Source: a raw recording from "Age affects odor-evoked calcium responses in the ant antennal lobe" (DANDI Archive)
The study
The authors image odour-evoked calcium signals in the antennal lobe of living clonal raider ants (Ooceraea biroi), about two weeks old (nurse-like) or two months old (forager-like), to ask whether odour coding differs with age. Ants receive five general odorants or two alarm pheromones at 3% or 48% in paraffin oil, or the solvent.

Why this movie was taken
It is one recording of many, not chosen for what it shows. A 60-day-old worker receives 48% 4-methyl-3-heptanone (alarm pheromone), triggered from 2.4 to 7.4 s. GCaMP6s in Orco-positive olfactory sensory neurons reports calcium in their axons in the glomeruli. Right antennal lobe; up is lateral, right is anterior, though the picture may be rotated or mirrored. Two-photon; top row: mean of 4 planes 25-70 µm deep; bottom: 4 planes 85-130 µm deep; glomeruli outside these planes are missed. Left: fluorescence, contrast set per row. Right: dF/F against the first 3 volumes (dark grey no change, brighter a rise, black a fall). 40 volumes, 1.21 s apart, 0-47.18 s; 0.385 µm per pixel. Aligned in x and y only: depth shifts can cause flicker or mottling, and bleaching slow dimming.

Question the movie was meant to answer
Does calcium in the sensory axons change around the odour pulse in this older ant and, if so, where, when and for how long?

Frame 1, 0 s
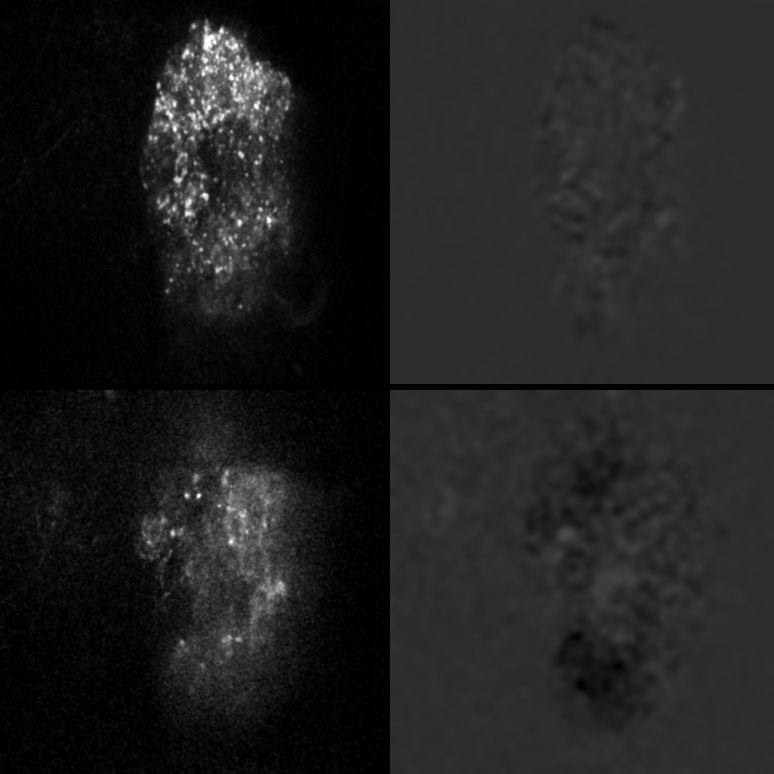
The antennal lobe is the ant's first olfactory relay. Sensory neurons in the antenna send axons into it, and in insects those expressing the same odorant receptor generally converge on one glomerulus, where they contact projection neurons and local interneurons. Only the Orco-positive sensory axons carry GCaMP6s here, so a rise reports calcium entering the input terminals, mostly through spiking, and says nothing directly about the unlabelled output cells. Earlier work in this species found that alarm pheromones activate only a few of its roughly 500 glomeruli. The test is whether 4-methyl-3-heptanone still recruits such input in a forager-aged worker.

The pheromone has not yet been triggered, so the axons are at rest. Resting GCaMP6s picks out dense puncta, probably axonal swellings and terminals, in the superficial lobe, and a fainter, more diffuse neuropil with a ring-like glomerulus at its posterior edge in the deep planes. Superficial axons sit close to baseline. Deep axons fall below it in a medial patch and, more weakly, a lateral one. Because this volume is part of its own baseline, that means those regions brighten within the next two volumes; a depth shift, spontaneous activity or signal at the trigger edge could explain it, and this frame cannot separate them.

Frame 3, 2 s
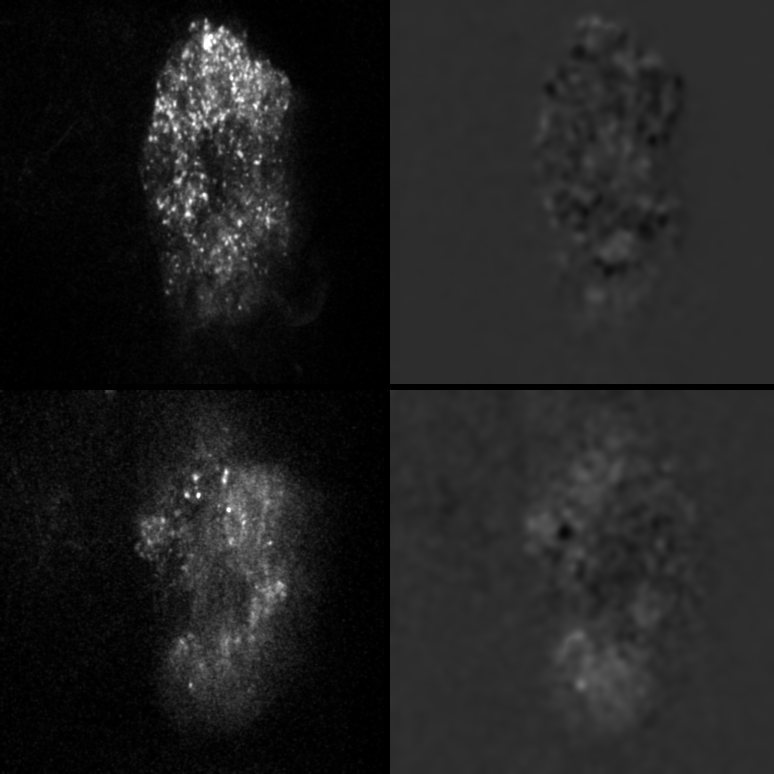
No odour response can yet be assigned to the sensory axons. The deep medial neuropil, a weaker lateral patch and the ring-like posterior glomerulus now sit modestly above baseline, with most of the change coming after 1 s. This volume falls at the valve trigger, so the earliest calcium entry is conceivable, though odour must still reach the antenna and GCaMP6s takes time to brighten.

Tissue movement in depth is the likelier main cause. A punctum beside the posterior glomerulus has vanished, the glomerulus itself looks more filled than ringed, and superficial axons show rises and falls side by side, as if a slightly different slice of the same arbours were in view. Pheromone input should instead brighten whole glomeruli and leave their shape alone.

The medial patch's fall at 0 s and rise now are partly one change measured against a shared mean. If some of this rise is real calcium, the baseline already includes it and later responses there will be understated.

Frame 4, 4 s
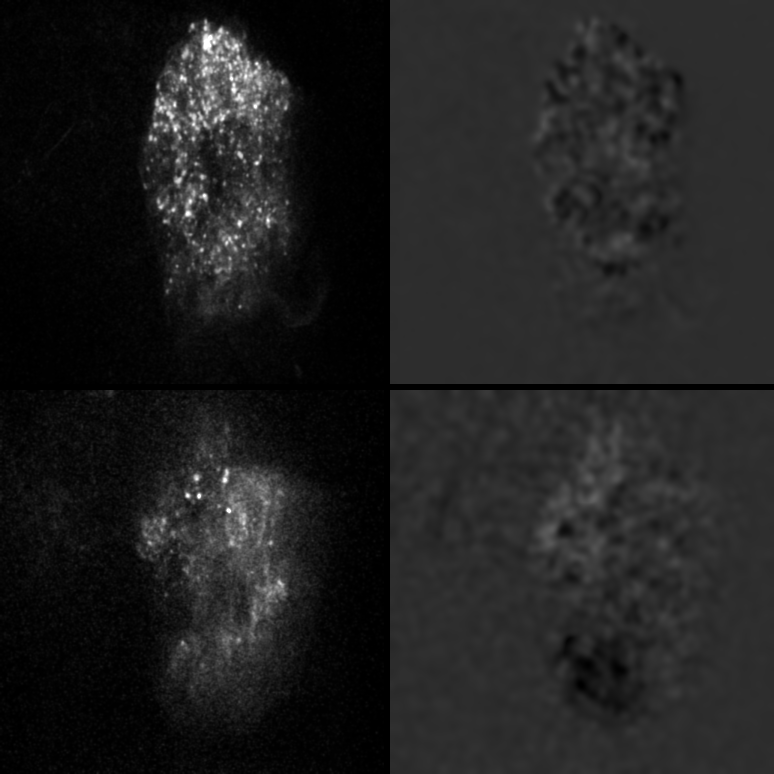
About a second into the pulse, the sensory axons show no clear pheromone-evoked rise. The deep medial neuropil, above baseline at 2 s, has dropped clearly below it within about one volume, while the superficial axons keep the same mix of small rises and falls. Because the baseline includes the brighter 2 s volume, this fall may be largely a return toward the dim state seen at 0 s.

A depth shift remains the likeliest cause: the fall is patchy, and the punctum beside the posterior glomerulus is still missing. A brief calcium transient near onset, or reduced terminal calcium through weaker firing or presynaptic inhibition by local interneurons, is possible but not shown here.

The posterior glomerulus and strands running laterally stay faintly raised, perhaps axons in a shifted slice. Their rise began around the trigger and has not grown, so it is weak evidence for odour-driven input.

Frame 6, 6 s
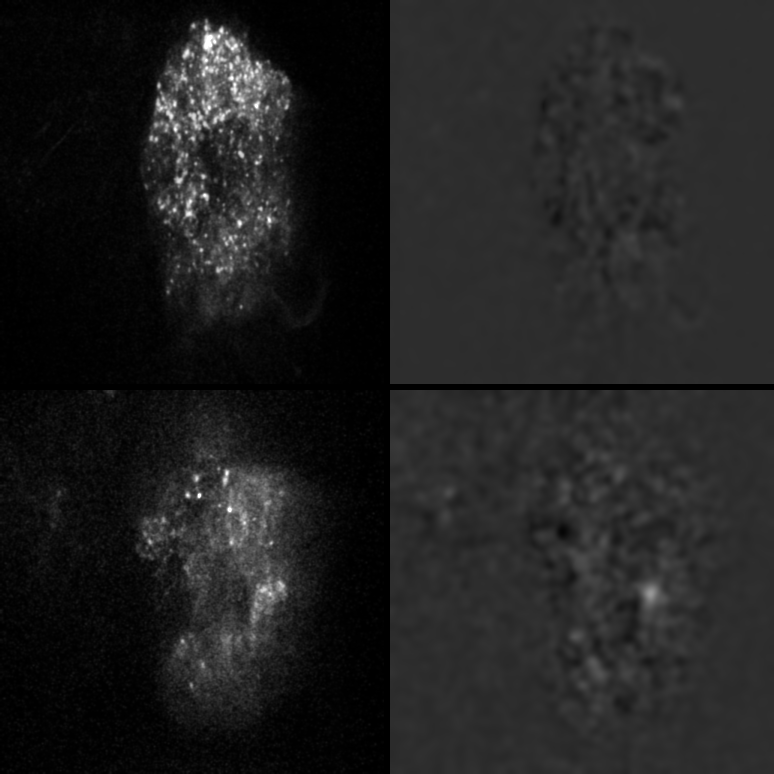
A small group of sensory axons at the anterior side of the deep lobe is now probably taking up calcium, the first good candidate for a pheromone response. A compact spot in an already bright cluster of terminals was barely raised at 5 s and stands clearly above baseline at 6 s, about 3.6 s after the trigger and still within the pulse. Its confined, focal shape fits input to one glomerulus or part of one, and GCaMP6s kinetics plus odour travel could account for some of the delay.

Elsewhere the axons return toward baseline. The medial neuropil stayed low through 5 s, then recovered in one volume, while the superficial mottling flattened and the rise in the posterior glomerulus and lateral strands faded. Such a joint reversal favours tissue shifting back in depth over presynaptic inhibition or odour-driven input there. The same shift could contribute to the spot, so its persistence in later volumes is the test.

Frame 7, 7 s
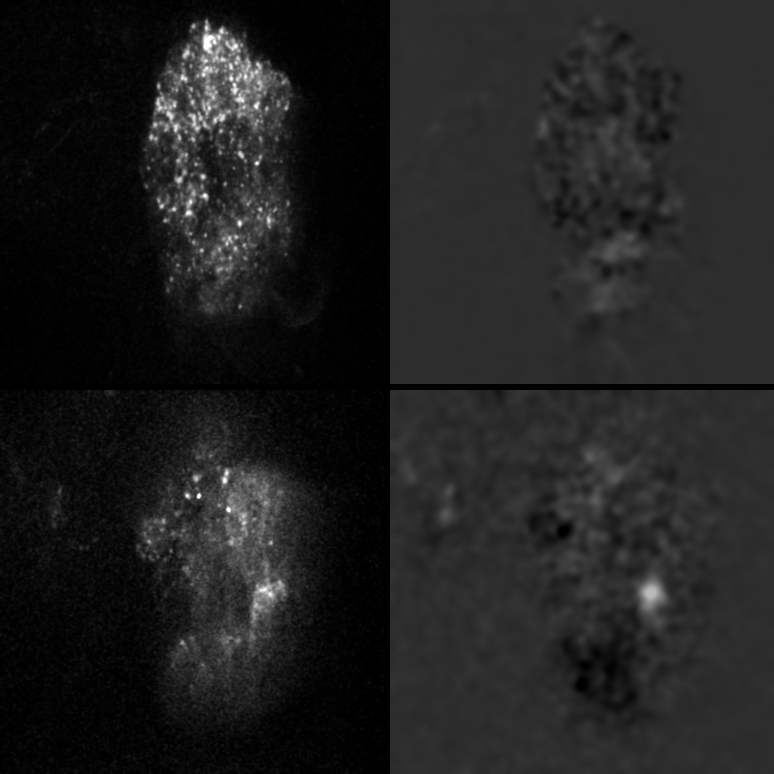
The sensory axons at the anterior side of the deep lobe are still loading calcium, which makes a pheromone response there much more convincing. The spot seen at 6 s has stayed in place, grown stronger and wider, and gained a fainter tail running medially along the same terminal cluster, just before the pulse ends. Continued firing of one receptor type's axons into one glomerulus, perhaps with a neighbour, would produce this local build-up, and GCaMP6s' slow decay would help it accumulate.

Tissue movement explains the spot poorly. The deep medial neuropil has fallen below baseline again, as at 4-5 s, yet the spot was barely raised then and is at its strongest now. That fall, alongside a weak rise in the superficial medial lobe and renewed mottling, suggests neuropil shifting between depths; presynaptic inhibition remains possible but is less likely. No other axons show a comparable focal rise, so the input looks sparse within the imaged planes.

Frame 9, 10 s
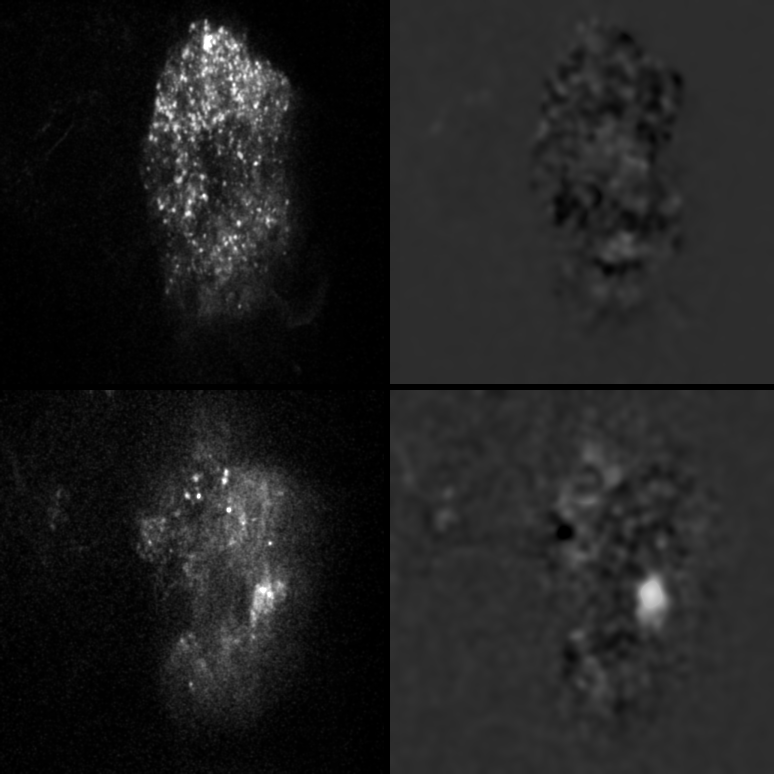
The sensory axons at the anterior side of the deep lobe keep gaining calcium after the valve has closed. Their spot rises from about +50% at 7 s to +70% at 8 s and +95% at about 9.7 s, 2.3 s after the pulse, and the once-faint medial tail is now clearly raised, making one elongated patch roughly 20 µm long over the bright terminal cluster. Slow GCaMP6s decay could hold a signal up, but continued growth suggests that calcium is still entering. This need not mean firing beyond the stimulus: the rise began some 2-4 s after the trigger, so if the odour reached the antenna late, it also left late. Lingering pheromone or prolonged firing could add to that. Later recruitment of a neighbouring glomerulus could explain the elongation; so could uneven filling of a single one.

The deep medial neuropil stays low through 8 s, then largely recovers within one volume, as it did at 2 and 6 s, while the spot climbs throughout. Swings recurring every third volume since the trigger suggest repeated movement of the brain, though sparse sampling could disguise the true rhythm, and the spot's independence from them supports odour-driven input. The superficial axons show only shifting mottling, and their weak medial rise fades, so the response remains confined to this site.

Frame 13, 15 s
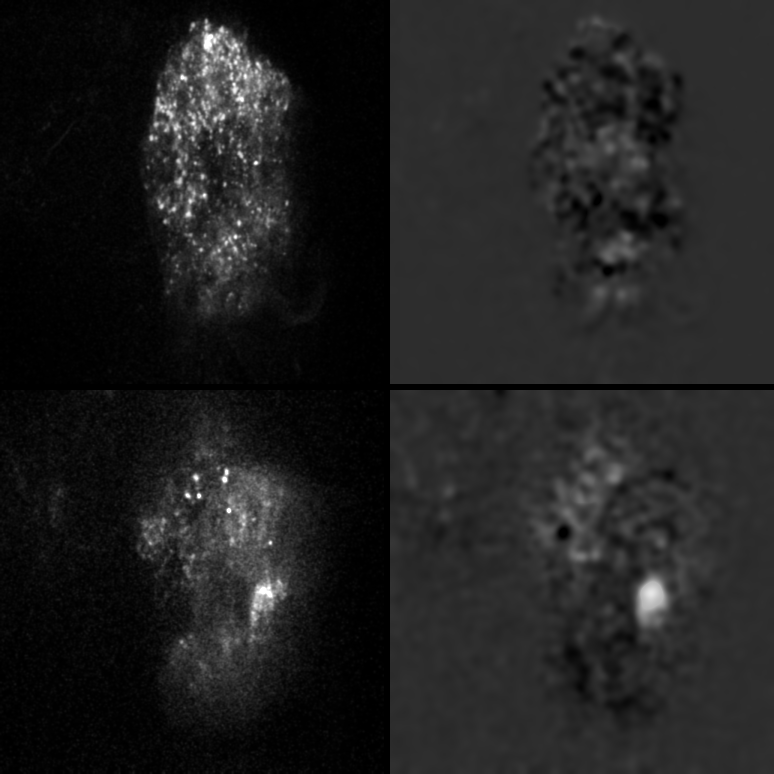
The anterior deep sensory axons hold their calcium on a plateau instead of recovering. The response patch keeps nearly the same place, outline and brightness from 10 s to about 14.5 s, some 7 s after the valve closed, with at most a slight spread of its bright core into the medial tail. GCaMP6s usually decays substantially over a few seconds after brief firing, so calcium is probably still being supplied. Lingering pheromone or prolonged receptor-neuron firing could do this, and slow calcium clearance from the terminals could add to it; the movie cannot separate them.

The deep medial neuropil drops sharply at 11 s and partly recovers by 14.5 s while the patch barely changes, again separating the response from tissue movement. Posterior and lateral deep axons become weakly and patchily raised, but the missing punctum and the mottled superficial axons suggest a lasting depth offset rather than a second responding glomerulus.

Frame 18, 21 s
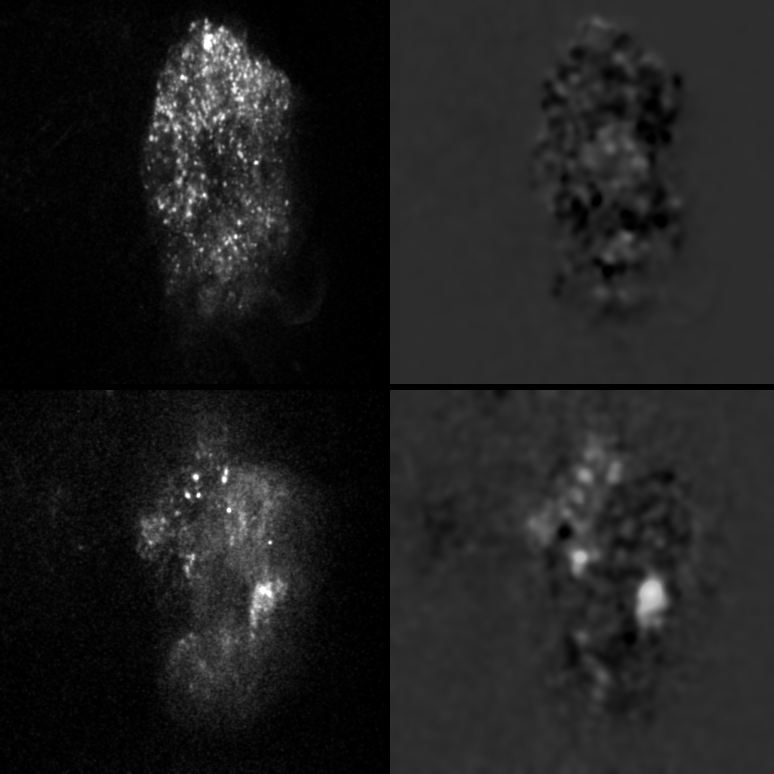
The anterior deep sensory axons still hold their calcium plateau. At 21 s, more than 13 s after the valve closed, the response patch keeps almost the same strength and outline, with no clear decay or further spread. GCaMP6s would normally have lost most of a brief signal by now, which strengthens the case for continuing calcium supply, from lingering pheromone or persistent firing, or for unusually slow clearance.

A second, smaller rise develops in a strand of axons at the medial edge of the posterior deep cluster, strengthening from about 16 to 18-19 s and then holding. It could be late input to another glomerulus. However, small puncta farther laterally sharpen over the same seconds, while the neighbouring anterior-lateral neuropil dims, so slow depth drift bringing different axons into view is more likely.

The medial neuropil drops at 16 s, stays low to 19 s and largely recovers by 21 s, independently of the patch, as before.

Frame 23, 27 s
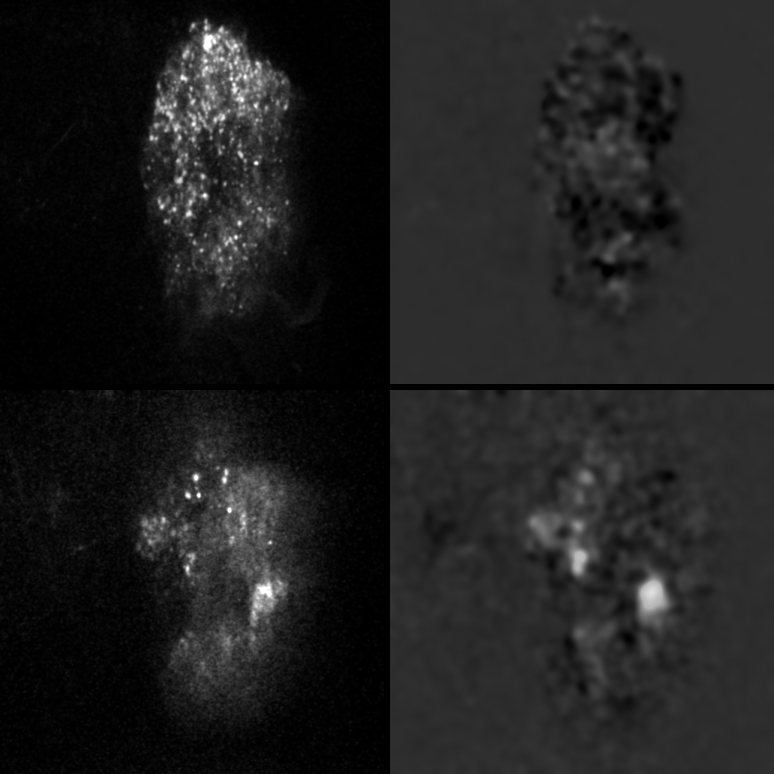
The anterior deep sensory axons remain loaded with calcium more than 19 s after the valve closed, with no clear recovery. The core of the patch averages close to +100% from 22 to 27 s, about what it was at 21 s. The medial tail, the last part to fill, is fainter at 27 s than at 24 s, but it has flickered over this range since 12 s, so its terminals cannot be said to be clearing calcium.

A depth shift is the likelier cause of the fainter tail because other structures change with the last volume: the missing punctum's dark spot weakens and the lateral puncta dim. The posterior glomerulus, which has brightened gradually to about +30%, and the strand at its medial side, near +50%, stay raised, so late weak input there is possible but unproven. In another recording of this ant with the same pheromone, puncta at the strand's place are bright before the odour and do not rise with it, which favours drift.

The medial neuropil drops at 22 and 25 s, recovering partly after the first fall and fully by 27 s, while the patch core holds. Repeated body or brain movement probably explains these swings better than inhibition.

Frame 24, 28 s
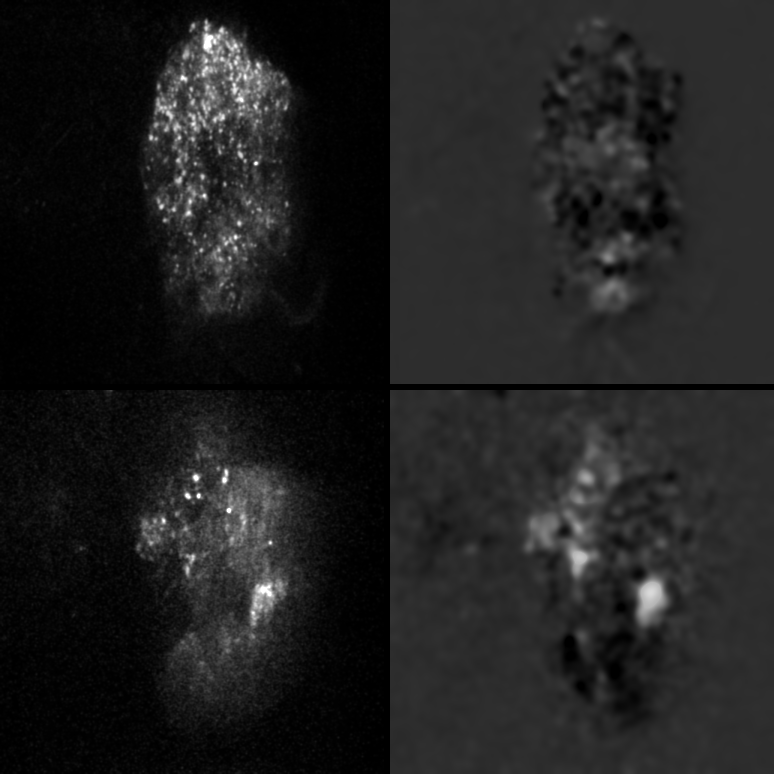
The anterior deep sensory axons still hold their calcium about 21 s after the valve closed. The core of the patch is nearly as strong as at 27 s, while the medial tail brightens slightly within one volume. Terminals would be unlikely to clear and refill so abruptly without new odour, so such small swings of the tail probably come from depth shifts across an unevenly filled group of terminals; a brief renewed burst of firing is less likely.

The rest of the lobe fits such a shift. In the same volume the deep medial neuropil drops below baseline, the superficial medial margin brightens slightly, and the posterior-lateral puncta sharpen together. The deep and superficial medial regions have not moved in a consistent opposite way through the recording, so their pairing here does not show which way the tissue moved. The posterior glomerulus and its medial strand stay raised but change shape with these movements, so they remain weak evidence for a second pheromone input.

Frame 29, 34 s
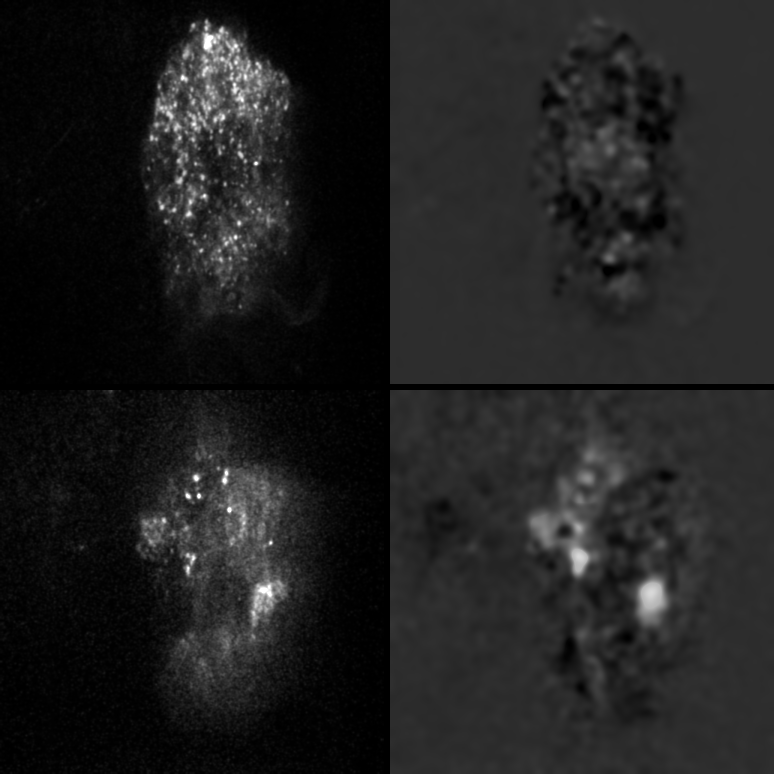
The anterior deep sensory axons still hold most of their calcium nearly 27 s after the valve closed, but the response may be starting to recover slowly. Its core averages about +90% from 28 to 34 s, roughly a tenth below its level at 10-19 s, with a low at 31 s and a partial rebound by 34 s. The medial tail flickers without losing strength overall, so the small fall is not led by the weaker terminals.

Dwindling receptor-neuron firing and calcium clearance could lower the core, and so could slow drift in depth. Fast tissue movement explains it less well: the medial neuropil drops sharply at 33 s, as it had at 28 s, and rebounds by 34 s, while the core changes little.

Meanwhile the strand medial to the posterior glomerulus keeps brightening, from about +55% at 28 s to +70% at 34 s, and the posterior glomerulus holds near +30%. A rise still growing this long after the pulse fits a slice drifting toward bright puncta better than pheromone input, although late, weak input cannot be excluded.

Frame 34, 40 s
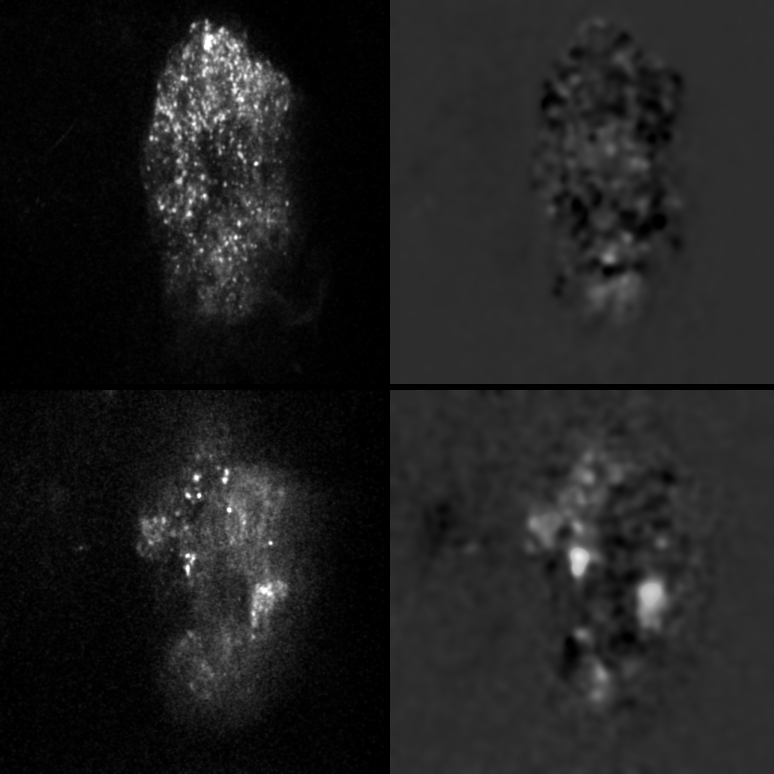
The anterior deep sensory axons still hold most of their calcium about 32 s after the valve closed, but a slow recovery is now measurable. The core of the patch averages about +80% from 35 to 40 s, a fifth below its level at 10-19 s. Nearby neuropil does not dim to match, so bleaching alone is a poor explanation. The medial tail keeps its strength, which is odd if all these terminals were clearing calcium together, so drift in depth may contribute. The slowness still fits persistent firing, lingering pheromone or slow calcium clearance.

The deep medial neuropil drops sharply at 35 s, recovers by 38 s and has a small patch above baseline at 40 s, as the superficial medial margin also brightens. Movement best explains a rise this late in a region that has swung since before the odour, though spontaneous activity is possible.

The strand at the medial side of the posterior glomerulus keeps climbing to about +90%, now stronger than the anterior core on average, while the posterior glomerulus stays near +30%. The strand's signal grows as the pheromone response declines, which again suggests bright puncta drifting into view, not a second input.

